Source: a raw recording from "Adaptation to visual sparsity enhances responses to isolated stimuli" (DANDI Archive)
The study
The authors image genetically targeted neurons of the motion-vision pathways in the optic lobe of living, head-fixed flies viewing light and dark patterns, and ask whether and how these neurons adapt to stimulus sparsity, that is, whether contrast changes are rare and isolated or dense.

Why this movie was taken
It is one of many recordings made to compare cell types and stimuli; it was not chosen for what it shows and may be uneventful. Mi1 neurons (ON-pathway medulla cells) of a 2-7-day-old female express GCaMP6f (brighter = more calcium) and the light-gated activator Chrimson (listed genotype: +; UAS-GC6f, UAS-ChrimsonR; R19F01/+). One two-photon plane. Top: background-subtracted fluorescence, fixed contrast. Bottom: change from each pixel's median in this clip (grey none, white brighter, black dimmer). The minute starts about 6.9 min into a 10 min recording; 168 frames, each averaging 3 raw frames, about 0.36 s apart (rate inferred, so times are approximate). Visual stimuli, activating light and their times are not recorded; nor is scale. Speckle is photon noise; paired black and white edges may be tissue motion, faint stripes stray stimulus light. Bleaching was not corrected.

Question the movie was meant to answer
Does calcium in these Mi1 neurons change during the minute, and if so when, where, in which direction, and together or separately across the field?

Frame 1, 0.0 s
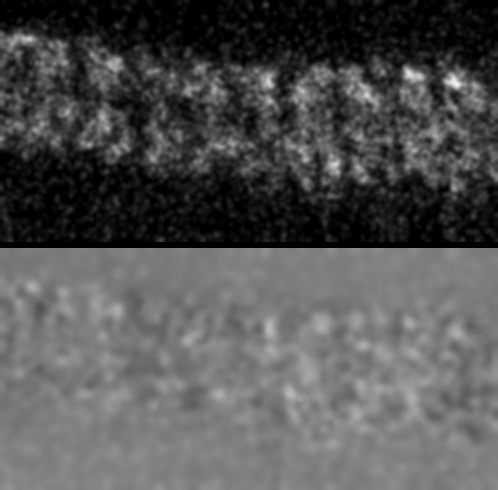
Mi1 neurons repeat about once per visual column across the medulla, so the fluorescent band is a row of neighbouring arbors, each sampling an adjacent point in visual space. The vertical clumps separated by dim gaps fit that columnar plan, and the brighter terminals along both margins, with weaker signal between, suggest two arbor levels joined by neurites. Which medulla layers these are cannot be told from this plane.

In other work, brightening hyperpolarizes L1, which releases less inhibitory glutamate; Mi1 is thereby depolarized, calcium enters its arbors, and it passes a cholinergic ON signal to T4 motion detectors. Mi1 signals are largely graded, so GCaMP6f reports a smoothed version of this drive. The study asks whether such responses depend on how rare or dense contrast changes are. Chrimson could also depolarize these cells directly, but no light times are recorded.

At this moment the Mi1 arbors sit near their typical calcium level for the minute: small brighter and dimmer patches intermingle, with no column-wide or field-wide rise. A few terminals along the upper margin are slightly above their median, perhaps from modest activity, though photon noise could produce much of this in one frame. Strong resting fluorescence in some terminals may reflect more indicator or membrane rather than more calcium.

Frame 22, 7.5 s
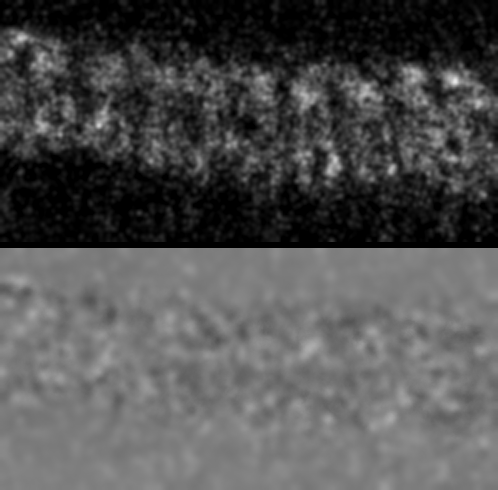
The Mi1 row stays close to its resting calcium level through these 7.5 s, with no shared rise or fall across columns. The best candidate for activity is a pair of columns just right of centre: from about 1.4 to 7.1 s their lower arbors and the neurite zone above them stay modestly raised, with a weaker and patchier gain at the upper level, and by 7.5 s most of it is gone. A rise spanning both levels is what a graded depolarization spreading through one or two Mi1 cells would probably produce, and its confinement would fit local visual input. It is weak, and the tissue is displaced most at about 2.5 s, when it looks strongest, so that peak is doubtful; several seconds of persistence are harder to blame on one shift, though a slow change of focus could mimic them.

The upper-margin terminals flip from slightly bright to slightly dark between 2.5 and 6.4 s, some with paired edges, which suggests small tissue shifts rather than calcium. That weakens the earlier suggestion of modest activity there. A quiet row does not show that stimuli were absent: sparse or poorly placed contrast changes could leave these columns near baseline.

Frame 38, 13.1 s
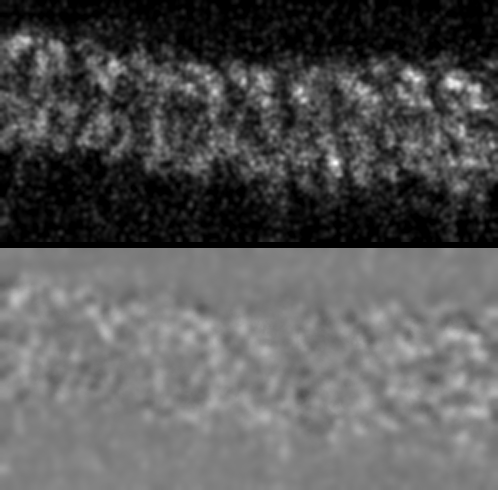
The Mi1 row ends this interval with a shared calcium rise. Mean fluorescence dips about 10% below rest at 10.6-11.0 s, is back by 12.1 s, then climbs to nearly 20% above rest at 12.8-13.1 s, at both arbor levels and from one end of the row to the other. So broad a gain, building over about a second, would fit a modest common depolarization, from wide-field ON input or Chrimson activation, perhaps released from the brief suppression before it. The arbors look no crisper than before and the tissue shifts little, so sideways movement explains it poorly, although a slow change of focus is not excluded.

Before that, columns varied separately. Near 8.5 s a column just right of centre brightens at both levels as its neighbour toward the right dims, and is back near baseline by 9.2 s. Local input could produce that, but at one or two frames it is close to the noise. At 11.4 s paired edges along several columns point to sideways tissue movement, which can fake such column-wide flips.

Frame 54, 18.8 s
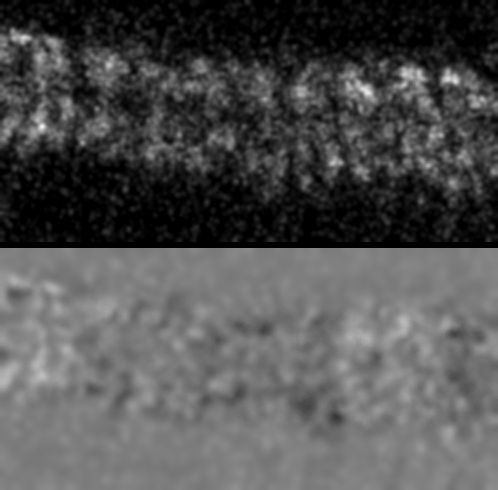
The Mi1 columns keep their shared rise for about 4 s and then let it fade unevenly. Mean fluorescence stays some 11-18% above rest from 13.1 to 17.0 s, at both arbor levels, and is almost back to rest by 18.8 s. Paired dark and bright edges along the upper margin at 14.2 s show the tissue shifting, but that is one frame within a plateau, so movement alone does not account for it. GCaMP6f would clear faster than this once calcium fell, so a weak maintained or repeated drive is more likely.

The left-end columns hold on longest. They are still nearly 20% up from 16.0 to about 18.8 s, with both levels involved, while central and right columns have mostly lost their gain. Longer-lasting ON input there would fit, though a slight tilt bringing that end into focus could do the same, and edges at its upper margin at 18.8 s show some movement.

At 18.5-18.8 s a few columns right of centre also brighten at both levels, while central columns and the far right end dim. Neighbouring Mi1 cells seeing different contrast could produce this, but it needs to persist.

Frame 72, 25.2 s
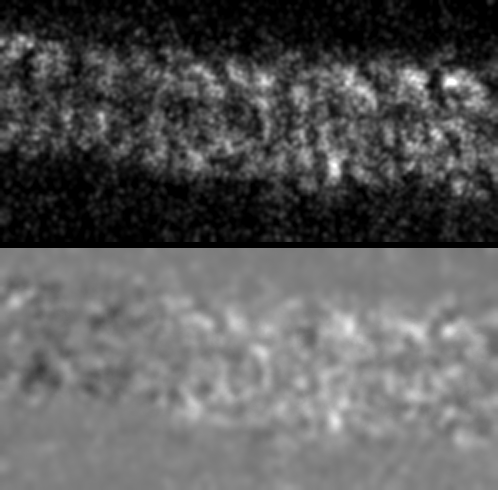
Mi1 columns from just left of centre to the right end now show the broadest and steepest calcium rise so far. The row sinks slowly to about 10% below rest by 22.4 s and recovers by 23.8-24.8 s; then, within a single frame step to 25.2 s, it reaches about 27% above rest. Central and right columns gain roughly 30-50% at both arbor levels and in much of the neurite zone between, with few matching dark edges. A net gain at this speed would fit ON input depolarizing many neighbouring Mi1 cells together, which GCaMP6f can follow within a fraction of a second. The left-end columns have not joined and sit near rest, so drive reaches the row unevenly, or later, or more weakly there.

The left end's earlier elevation lasts until about 20.9 s and fades by 23.1 s, while the brightening right of centre at 18.8 s is mostly gone by 20.9 s. Edges at 22.0 s mark the largest tissue shift of the interval, but the tissue is close to its usual position when the new rise begins.

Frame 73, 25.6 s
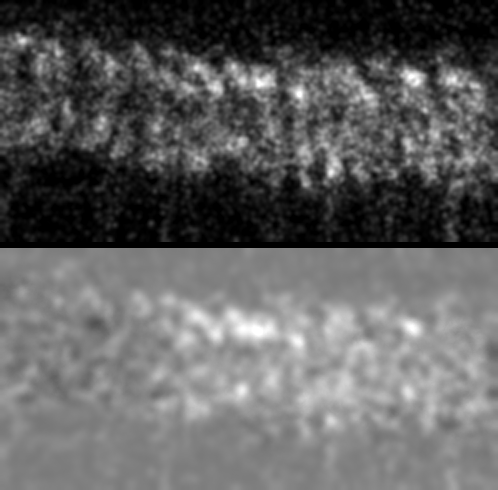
The central Mi1 columns carry the rise further and the left end begins to join, which makes a real, row-wide calcium increase likely. Between 25.2 and 25.6 s the row climbs from about 27% to 47% above rest. Central upper-level terminals nearly double, the strongest cluster so far, with smaller gains at the lower level; the columns just left of centre reach 40-60%, and the left end is now some 10% up. There is little matching darkening, so sideways movement explains this poorly. Continued ON depolarization could produce it, with calcium building in neighbouring arbors and GCaMP6f lagging behind voltage.

The increase is shared in time but unequal in size, as it would be if the same drive reached columns with different strength. Chrimson could also do this, but Mi1 cells of another fly whose listed genotype lacks Chrimson, recorded at the same point of its session, rise across their whole row at the same moment, so a scheduled visual stimulus is the better explanation.

Faint vertical processes also appear below the band, probably neurites extending beyond these arbors. Since they brighten together with the arbors, calcium rising in them is the simplest reading, though focus is not excluded.

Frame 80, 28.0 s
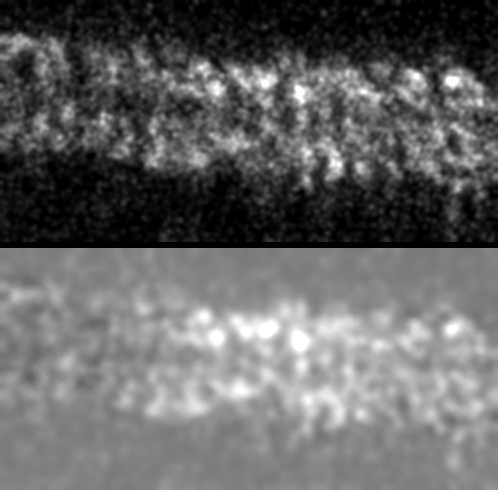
The Mi1 row holds its raised calcium as a plateau, the most sustained increase so far. From 25.9 to 28.0 s its mean stays about 55-65% above rest. The same few central upper-level terminals remain more than twice as bright as at rest, the lower level joins them clearly, and at 25.9-26.3 and 27.7 s one central column also brightens along the neurite between. Involvement of the whole arbor would fit graded depolarization spreading through each cell.

The right-hand columns are up by about half and the left end by about a quarter, so drive is unequal but not confined to one region. In other work, Mi1 calcium jumps at a light step and decays within 2 s to a plateau that lasts through a 5 s flash (PMC6845231). No such early peak is obvious here, so continuing or repeated ON input is likelier than a single step, though a maintained bright phase remains possible.

Tissue movement produces paired edges at the left upper margin at 27.3 s, yet the rise survives it. The faint processes below the band stay brighter than before the rise, consistent with calcium in neurites of the same cells.

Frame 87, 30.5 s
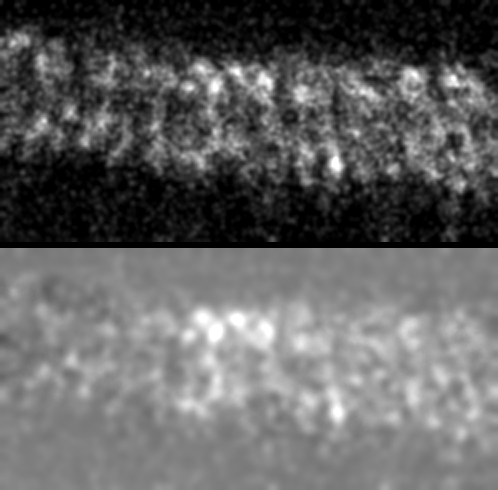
The Mi1 calcium plateau continues almost unchanged rather than narrowing. From 28.0 to 30.5 s the row mean stays about 55-60% above rest: its core, a few adjacent upper-level terminals, is still more than doubled, columns right of centre stay up by roughly 70%, those at the right end by about half and those at the left end by about a quarter. One upper terminal just right of centre fluctuates from frame to frame, dipping at 29.1 s and recovering, but by no more than the noise of so small a spot.

The lower arbors take part throughout. One lower terminal right of centre has been raised since the onset and stands out from 28.8 s, holding some 70-90% above rest. Its upper partner is up by a similar proportion, so there is no clear difference in calcium between the two levels here.

A plateau of 5 s with fixed proportions between columns would fit a maintained drive whose strength, or whose overlap with each cell's visual point, differs along the row. GCaMP6f decay after a brief event could not hold it this long.

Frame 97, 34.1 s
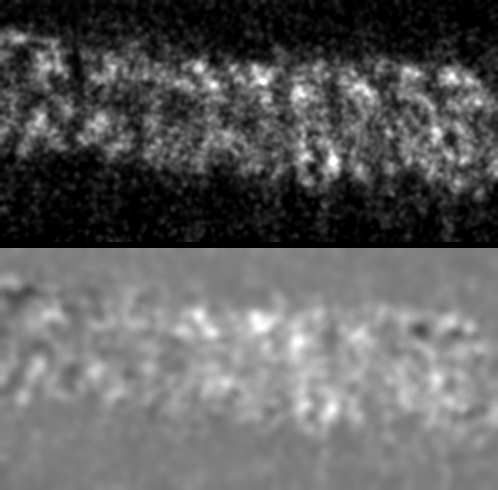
The Mi1 row stays raised while its central peak slowly eases. Between 30.5 and 34.1 s the central upper terminals slip from about 120% to 85% above rest, whereas the right-end columns remain some 35-50% up and the left end about a quarter up, so the row mean falls only from about 54% to 46%. GCaMP6f should clear within about a second once calcium falls, so this gradual decline probably reflects adaptation or waning drive in the most active columns, although bleaching of the brightest terminals or slow drift through focus could add to it.

Just right of centre, the bright lower terminal holds at about 75% above rest, dips at 33.7 s and is largely back at 34.1 s. Its neighbour's upper and lower arbors are also raised throughout. With both levels involved, sustained depolarization of these whole cells is plausible; they now match the centre more closely because the centre has weakened, not because activity has moved.

Paired edges at the left upper margin from 32.3 s and near the right end at 34.1 s indicate movement, so small changes there cannot be read as calcium.

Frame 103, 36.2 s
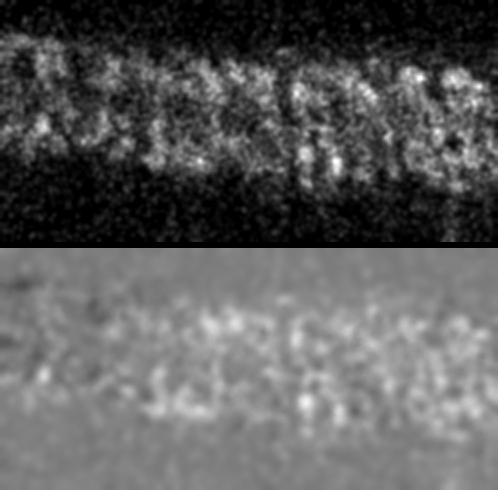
The Mi1 row is still on its raised plateau, some 40-50% above rest, with the central upper terminals and the sites just right of centre now about equally active. The lower terminal right of centre stays 70-85% above rest from 34.4 to 35.5 s and softens over the last two frames, while the arbor beside it does not, so that softening may be local or only noise. The central upper terminals go on easing, from about 85% to 70%, and the left end is only weakly raised.

The upper terminal slightly left of the bright lower one stays raised throughout, and at 35.5 s a faint oblique path of raised signal joins the two. They may therefore be two arbor levels of one depolarized cell whose neurite crosses the plane at a slant, rather than neighbouring columns, though one frame is thin evidence.

At 36.2 s lower arbors left of centre brighten together. That is new in this frame and must persist, because movement could bring those arbors into focus. The slow, shared easing would fit adaptation of Mi1 or of its inputs under continuing drive, but bleaching cannot be separated from it here.

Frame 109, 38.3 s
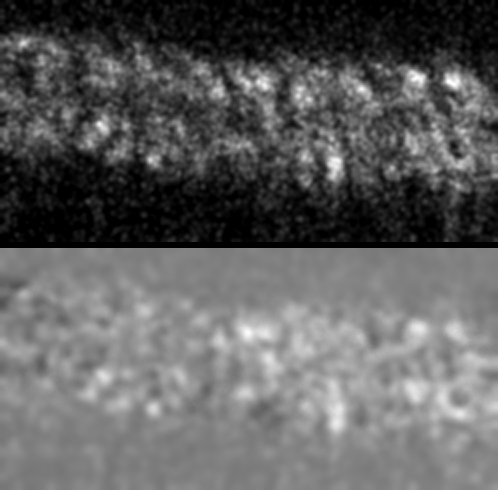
The Mi1 row remains raised, about 36-45% above rest, and the cell, or pair of cells, just right of centre is among its steadiest sites. Its lower terminal, soft at 36.2 s, recovers by 36.6 s and stays some 50-75% above rest through 38.3 s. The upper terminal slightly to its left is high until 37.6 s, then softens. An oblique trail of signal links the two at 37.6 s, modestly strengthening the idea that one slanting neurite joins them. Their later divergence is small enough to be noise; a process below the lower terminal, brightest at 36.9 and 38.0 s, probably belongs to the same active neurites.

The left-of-centre lower arbors keep a modest rise until about 37.3 s, then fade, so that gain was brief. At 38.3 s central upper terminals and lower arbors farther left brighten, too recently to count as sustained. Upper terminals near the right end dip at 37.6 s, with dark edges, and return, so movement probably contributes. Overall, columns differ in strength but nearly all stay above rest together, which fits one continuing drive of unequal effect better than independent local events.

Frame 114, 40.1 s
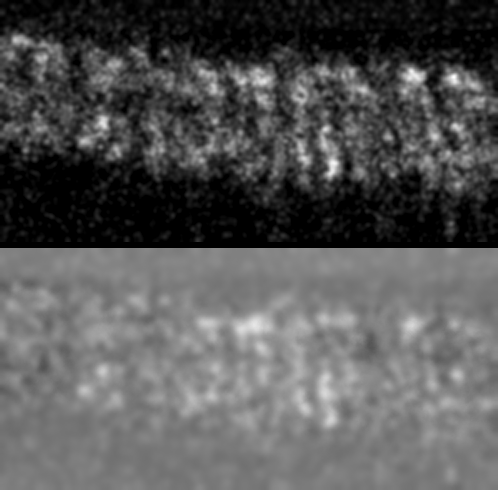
The Mi1 row holds its raised calcium until 39.8 s and then drops abruptly, which looks like the end of the drive. Until then the mean is about 42-49% above rest, central upper terminals keep the brightening that was too recent to count at 38.3 s, and the lower terminal just right of centre stays about 60% up. By 40.1 s, one frame later, the row has fallen to about 24%.

The loss is shared but uneven. Right-end columns fall from about 50% to below 20%, while central upper terminals slip only from 77% to 56%, and the left end, weakly raised before, falls slightly. Calcium clearing at different speeds, or ON input leaving the columns in sequence, could produce that. In this same frame the background outside the tissue shows an unusual gradient, a possible sign of stray stimulus light changing at that moment; it is several times smaller than the fall in the arbors, so it cannot account for it.

At 40.1 s two parallel processes rise from lower arbors right of centre. They could be neurites of neighbouring cells, which makes the single slanting neurite I proposed less certain.

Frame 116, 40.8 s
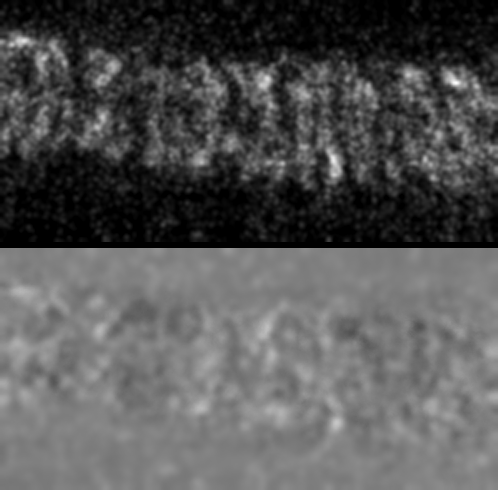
The Mi1 row goes on losing its raised calcium, falling from about 24% to 12% above rest within about 0.7 s. Central upper terminals, which lagged at 40.1 s, now fall from 56% to 31%; right-end columns are already close to rest, and those left of centre drop back as well. By 40.8 s a thin oblique streak and weak patches remain above median in the centre, and the lower terminal just right of centre keeps a small excess at its tip.

If ON drive stopped just before 40.1 s, calcium clearance and GCaMP6f decay could be this fast. The continuing fall over successive frames, across columns with different starting levels, supports that reading. Paired edges cross the left upper margin at 40.5 s, but the tissue barely shifts overall, so movement explains little of the loss, although it may have redrawn the outlines of single columns. The slower centre may simply have had more calcium to clear, or may have been released later.

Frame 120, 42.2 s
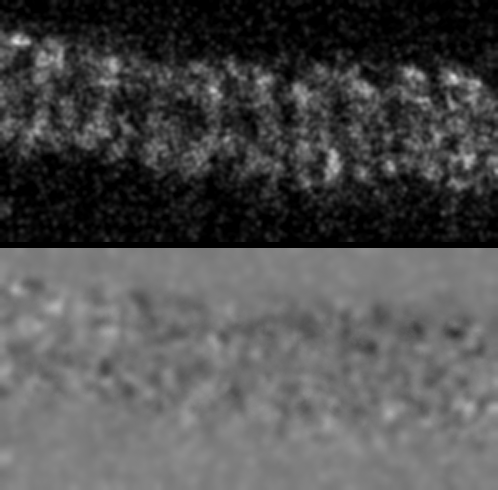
The Mi1 row finishes its descent to resting calcium, with the central columns last. Central upper terminals are still about 25% above rest at 41.2 s, 16% at 41.5 s and slightly below it by 41.9-42.2 s, when the row mean is about 6% under its earlier resting level. ON drive ending around 40 s, followed by calcium clearance and GCaMP6f decay, would produce this smooth fade over about 2 s, and the lack of any rebound supports it over a momentary movement artefact.

The lower terminal just right of centre remains among the brightest structures yet sits close to its median, apart from a slight glow at 41.9 s. Its brightness now probably reflects indicator or membrane content more than extra calcium.

Upper arbors toward the right end stay at or slightly below median throughout, while some lower ones there are brighter at 42.2 s. Opposite changes at the two margins suggest a small tissue shift rather than inhibition. The left end's modest upper-level rise also carries paired edges, so it remains doubtful.

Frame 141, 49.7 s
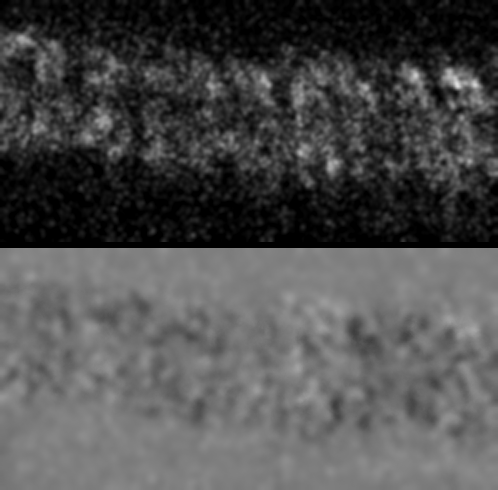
The Mi1 row settles below its earlier resting calcium for most of these 7.5 s, and the central hotspots do not return. Upper arbors right of centre are dimmest, about 20-35% under their level in the first 12 s, and central columns about 15% under, while the left end is close to its own. That makes the opposing-margin shift I favoured at 42.2 s a less complete explanation. The dip cannot come only from a median that includes the active period, since it undercuts the earlier rest too. Loss of ON drive after strong activity, or active inhibition, is possible: in other work, darkening depolarizes L1, and Mi1 hyperpolarizes and its calcium falls below rest (PMC6079023). The columns that rose most now dip, which could mean adaptation, but bleaching of those same terminals could look alike.

The dimming lifts briefly: at 47.6-48.6 s the row is within a few percent of rest before sinking again by 49.0 s, which bleaching would not do. Small tissue shifts still make the darkest spots wander.

At 49.7 s a column just right of centre brightens weakly at both levels while its right-hand neighbours dim; local input or sideways movement could cause that, so it must persist.

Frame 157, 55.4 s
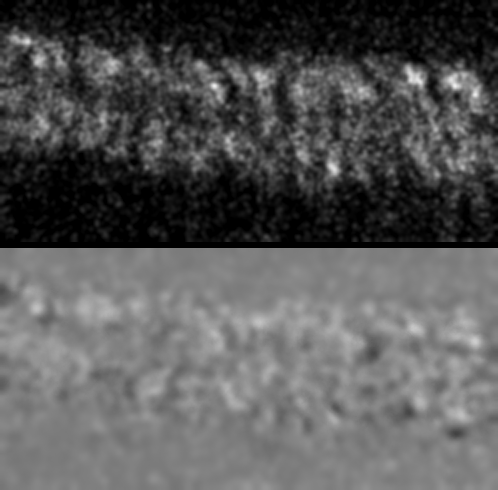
The Mi1 row stays below its earlier resting calcium for most of this interval, then ends with a rise along its whole length. Columns from centre to right are dimmest at about 51-52 s and the row is within a few percent of rest by 53.6-54.7 s. It edges up at 55.0 s and reaches about 20% above rest at 55.4 s, with upper and lower arbors at both ends taking part and only a few dark patches, notably one upper arbor right of centre.

Because the left end rises at once with the rest, this onset is more evenly shared than the one at 25.2 s; widespread ON input or Chrimson drive could produce it. At 55.0 s the background outside the tissue again shows the unusual gradient seen at 40.1 s, a possible sign of stray stimulus light changing, which favours a visual event. Paired edges at 53.6 s and a small shift at 55.0 s show movement, but the arbors do not become sharper, so refocusing is not needed to explain the gain.

The recovery makes bleaching a poor sole explanation for the earlier dimming. The weak column just right of centre at 49.7 s did not persist, so it was probably noise or movement.

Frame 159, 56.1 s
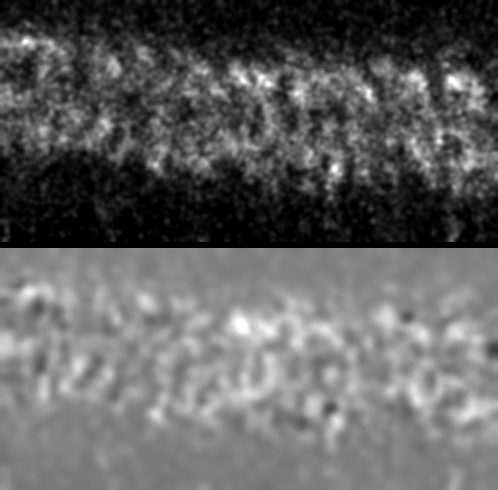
The Mi1 row keeps climbing, from about 20% above rest at 55.4 s to 34% at 55.7 s and 48% at 56.1 s, so the shared increase is now well established. Two adjacent central upper terminals brighten sharply by 55.7 s and stay well above median at 56.1 s, as do upper and lower arbors near the right end, and the left end is up by about 30%. By 56.1 s the gain includes the neurite zone between levels in the centre, and it outweighs the scattered dark spots. Graded depolarization of many Mi1 cells, strongest in a few columns, could produce this; widespread but unequal ON input or Chrimson drive are both possible.

The tissue is also moving: bright and dark edges pair at the left upper margin and beside the lower terminal just right of centre, so the sharpest spots may be exaggerated. Sideways movement would not raise every region at once, however. Faint processes appear below the band, as they did near 25.6 s; since they brighten along with the arbors both times, they are probably neurites of the same cells filling with calcium rather than a sign of focus alone.

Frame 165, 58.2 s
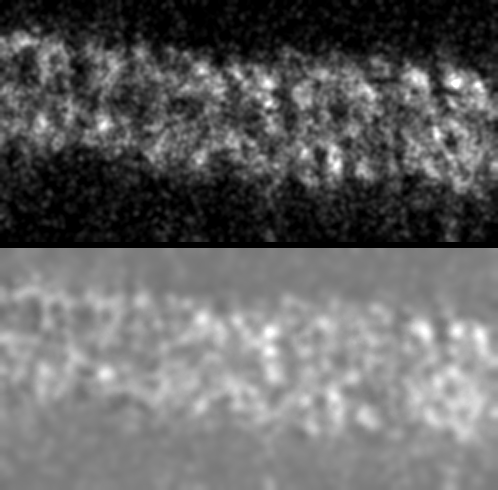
The Mi1 row holds its raised calcium through 58.2 s, about 3 s after it appeared, so this is now a sustained, row-wide increase with local peaks. The mean stays about 43-60% above rest. The central upper terminals are strongest until 57.5 s; then one central column stands out, its signal running from the upper arbor down the neurite zone at 57.9-58.2 s, as graded depolarization spreading through one Mi1 cell would probably look, while its neighbours stay raised.

Near the right end, upper terminals flare at 56.4 and 57.5 s with dark edges above them, when the tissue is displaced most, so movement exaggerates those peaks. By 58.2 s, however, the lower arbors there brighten broadly with little matching darkening, which fits calcium better. The left end takes part throughout, some 25-50% up at both levels, which is more than during the rise that began at 25.2 s.

Continuing ON input of unequal strength across columns, or uneven Chrimson drive, could sustain this pattern. Faint processes below the band recur from 57.2 s, as expected if neurites of the active cells carry the signal too.

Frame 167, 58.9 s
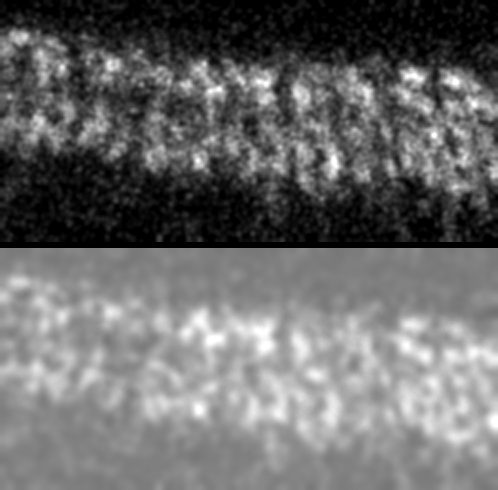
The Mi1 row's calcium takes a further shared step, to the highest and most widely shared level of the minute so far. The mean goes from about 60% above rest at 58.2 s to 65% at 58.6 s and 79% at 58.9 s. At 58.6 s it is still strongest from the centre rightward: the central column keeps its trail from the upper arbor down the neurite zone, and the lower terminal just right of centre flares. By 58.9 s central upper terminals on both sides brighten, the lower arbors gain across the row, and the left end, already raised by nearly half, reaches over 60% at both levels.

With both ends involved and almost nothing below median, a common depolarization explains the pattern better than purely local contrast. Widespread ON input or Chrimson drive could supply it, with local peaks reflecting unequal drive or indicator content.

The last step rests on one frame. Dark patches among the right-end upper terminals at 58.6 s show movement, but the columns do not sharpen as they brighten, so refocusing is an unlikely source of so general a gain.

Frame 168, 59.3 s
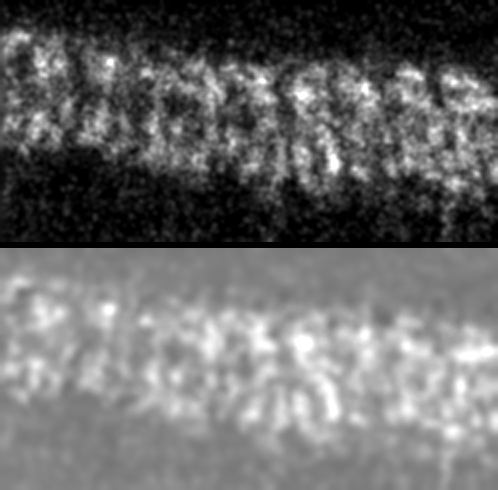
The Mi1 row keeps its shared calcium rise into a second frame, with both arbor levels and both ends still mostly above median, so the broad increase at 58.9 s was not a one-frame flicker. Common depolarization, from widespread ON input or Chrimson, remains plausible.

The peak shifts within the row. Several central upper terminals soften, while one just right of centre becomes the brightest site, and a nearly continuous curved trail now runs from it to the lower terminal. This revives the single slanting neurite I proposed at 36.2 s and doubted at 40.1 s: graded depolarization filling one cell's two arbors would look like this, although overlapping neighbours could too.

The tissue probably moved as well. Neurite-zone gaps in the central columns darken, neighbouring lower processes sharpen into parallel strands, and a process extends below the band near the right end. A changed focal slice could therefore redistribute the peaks without any cell-by-cell change in calcium.

